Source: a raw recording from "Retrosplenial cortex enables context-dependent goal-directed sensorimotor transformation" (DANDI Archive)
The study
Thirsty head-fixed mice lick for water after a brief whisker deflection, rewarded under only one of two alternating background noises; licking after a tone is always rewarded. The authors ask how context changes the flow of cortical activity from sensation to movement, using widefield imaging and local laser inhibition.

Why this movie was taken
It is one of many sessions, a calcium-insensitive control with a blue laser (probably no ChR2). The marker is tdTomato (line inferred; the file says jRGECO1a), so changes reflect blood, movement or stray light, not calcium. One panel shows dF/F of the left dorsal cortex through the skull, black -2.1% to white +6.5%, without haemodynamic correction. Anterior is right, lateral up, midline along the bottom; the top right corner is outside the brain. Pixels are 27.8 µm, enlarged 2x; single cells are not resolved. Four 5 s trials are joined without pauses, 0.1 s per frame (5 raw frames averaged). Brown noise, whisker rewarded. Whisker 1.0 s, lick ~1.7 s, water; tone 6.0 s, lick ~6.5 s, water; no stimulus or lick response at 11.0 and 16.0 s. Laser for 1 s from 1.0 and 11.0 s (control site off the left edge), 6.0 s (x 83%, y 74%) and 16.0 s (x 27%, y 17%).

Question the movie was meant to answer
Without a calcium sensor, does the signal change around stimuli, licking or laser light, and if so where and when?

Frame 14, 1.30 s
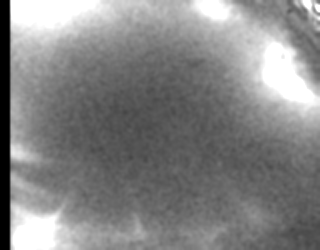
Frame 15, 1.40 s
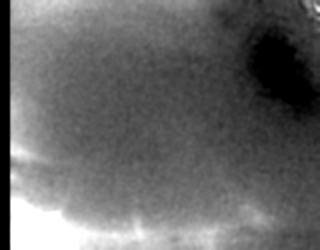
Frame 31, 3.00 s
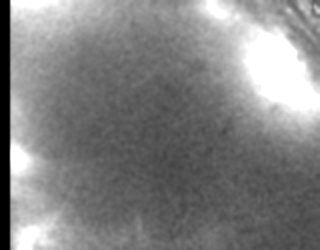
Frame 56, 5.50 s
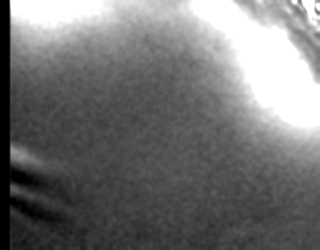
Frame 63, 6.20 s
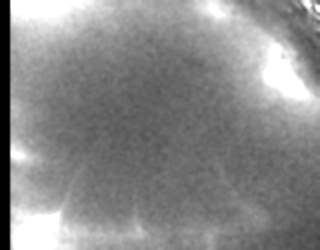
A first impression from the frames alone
The same two-stage reversal comes before both licks and recurs with no stimulus or detected lick. Seen: posteromedial gain and lateral shrinkage start together, then the lateral margin flips below the scale. The delay is about 0.2 s after whisker (1.20 to 1.40 s) and tone (6.10 to 6.30 s), and about 0.3-0.4 s in the two unstimulated events (12.80 to 13.20 s, 17.00 to 17.30 s). The last event includes a brief lateral rebound. Inference: a fairly fixed motor sequence (postural or orienting act, then jaw or face movement) is triggered by touch or sound or released spontaneously, and runs faster when cued. In calcium-sensor data its timing would overlap sensation-to-lick activity and could pass for medial activation with frontal suppression. Four events only, at 0.1 s resolution.

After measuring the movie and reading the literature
Two-step movement artefact precedes licks in sensor-free mouse
In one mouse whose brain fluorescence cannot report nerve activity, the image brightened near the midline and about a third of a second later darkened at the side in seven events, four before licks and three with no recorded lick, most likely because the animal moved.

The decisive tests, body video and the raw 50 Hz frames, were not available, so cause is inferred.

What is seen: in mouse PB198, carrying calcium-blind tdTomato (inferred), the posteromedial cortex and midline brighten and the lateral cortex then darkens in 4 of 4 trials of this clip: after touch, after a tone, and twice with no stimulus or lick response. A second session adds three whisker-triggered events, one with no lick response, and one event with the medial step alone. Seven of eight large medial rises therefore have both steps. All eight large lateral falls follow a medial rise.

The half-crossing delay is 0.28-0.44 s in the seven events, or 0.13-0.31 s measured from the midline. Could processing produce it? Clipping exaggerates the 'flip', but the lag holds in inner lateral pixels at three thresholds. Averaging to 0.1 s blurs edges but is shorter than most of the delay. Subtracting a fixed value per pixel cannot change timing. No event spans a trial join. The excerpt is only four consecutive trials per session, so frequency across a session is unknown.

Several measurements go against the first reading. Delays are no shorter when cued (0.34-0.40 s, five events; uncued 0.28 and 0.44 s). Lateral shrinkage does not accompany the medial rise at 12.8 s. At the anterior edge a dip can start with, or in one event before, the midline rise, so the steps overlap there. The pooled lead-lag statistic is also significant in PB197 movies without the full sequence and weakens without the full events, so it proves little.

Movement in two separable steps is the best explanation. Texture outside the brain changes at or just before the medial rise in eight of eight large events, including the medial-only one, and the changes are too fast for mainly blood. Yet outside-brain texture changes strongly in the laser-free PB198 clip without the sequence, and nothing identifies posture or jaw. The three uncued large events start 0-0.8 s after laser-off, so a reaction to it is not excluded. Lateral half-fall precedes the recorded lick in four of four lick trials, narrowly after the tone.

The sequence repeats clearly in one of five other movies, and in one of three mice. The passages of the source that I read describe only averaged controls lacking sensory activation. The nearest paper reports small midline and frontal positives in tdTomato mice in a similar task. The caution is known; what is left is the ordered, per-event signature in a single mouse.

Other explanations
1. One smooth change seen through clipping: about 5% for the whole effect. For: heavy saturation and early anterolateral dips. Against: lag in inner unclipped lateral pixels at three thresholds in 7 of 7 events, and 1 medial-only event.
2. Movement plus a substantial blood component: about 10%. For: midline vessels brighten. Against: speed. No reflectance channel to test it.
3. Laser: about 2% as direct cause. Onset alone at 11.0 and 16.0 s does nothing comparable (0 of 2). Against my dismissal: all three uncued large events (12.8, 17.0 s; 12.4 s in the other session) begin 0-0.8 s after laser-off, so a behavioural reaction to laser-off, or release at trial end, is not excluded. The laser-free PB198 clip does not show the sequence.
4. Tongue contact: unlikely. Lateral half-fall (1.48, 6.36, 1.61, 6.61 s) precedes the first lick (~1.7, ~6.5, ~2.0, ~6.9 s) in 4 of 4 lick trials, but by only about 0.14 s after the tone, near the 0.1 s resolution. Jaw opening or undetected licks remain possible.
5. Neural signal: about 1%, if the inferred marker is wrong.

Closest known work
Nearest: PMC8285666 (opened passages). Similar whisker-to-lick task, tdTomato controls with some positive signals in midline and frontal regions, called intrinsic and smaller than in sensor mice. Left as new: a per-event medial-then-lateral order with 0.28-0.44 s delay, recurrence without stimulus or recorded lick, and one medial-only event, in one mouse.
PMC12119086 (opened passages): GFP changes of about 1% at locomotion onset, attributed mainly to vessels, small brain motion. Same caution, different kinetics and cause.
PMC9905016 (opened passages): sounds evoke stereotyped uninstructed movements, some within 50 ms. Supports cue-triggered movement; measures neurons and video.
PMC13313688 (source, opened in part): controls lack sensory activation.

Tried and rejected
Clipping as sole cause: not supported. Faster when cued: not supported, 5 cued against 2 uncued. Direct laser-onset artefact: not supported (0 of 2). Pooled lead-lag statistic as proof: rejected as non-specific. Generality to other mice: not supported. Raw-rate and video alignment: not possible. Brain-motion searches gave no closer match.

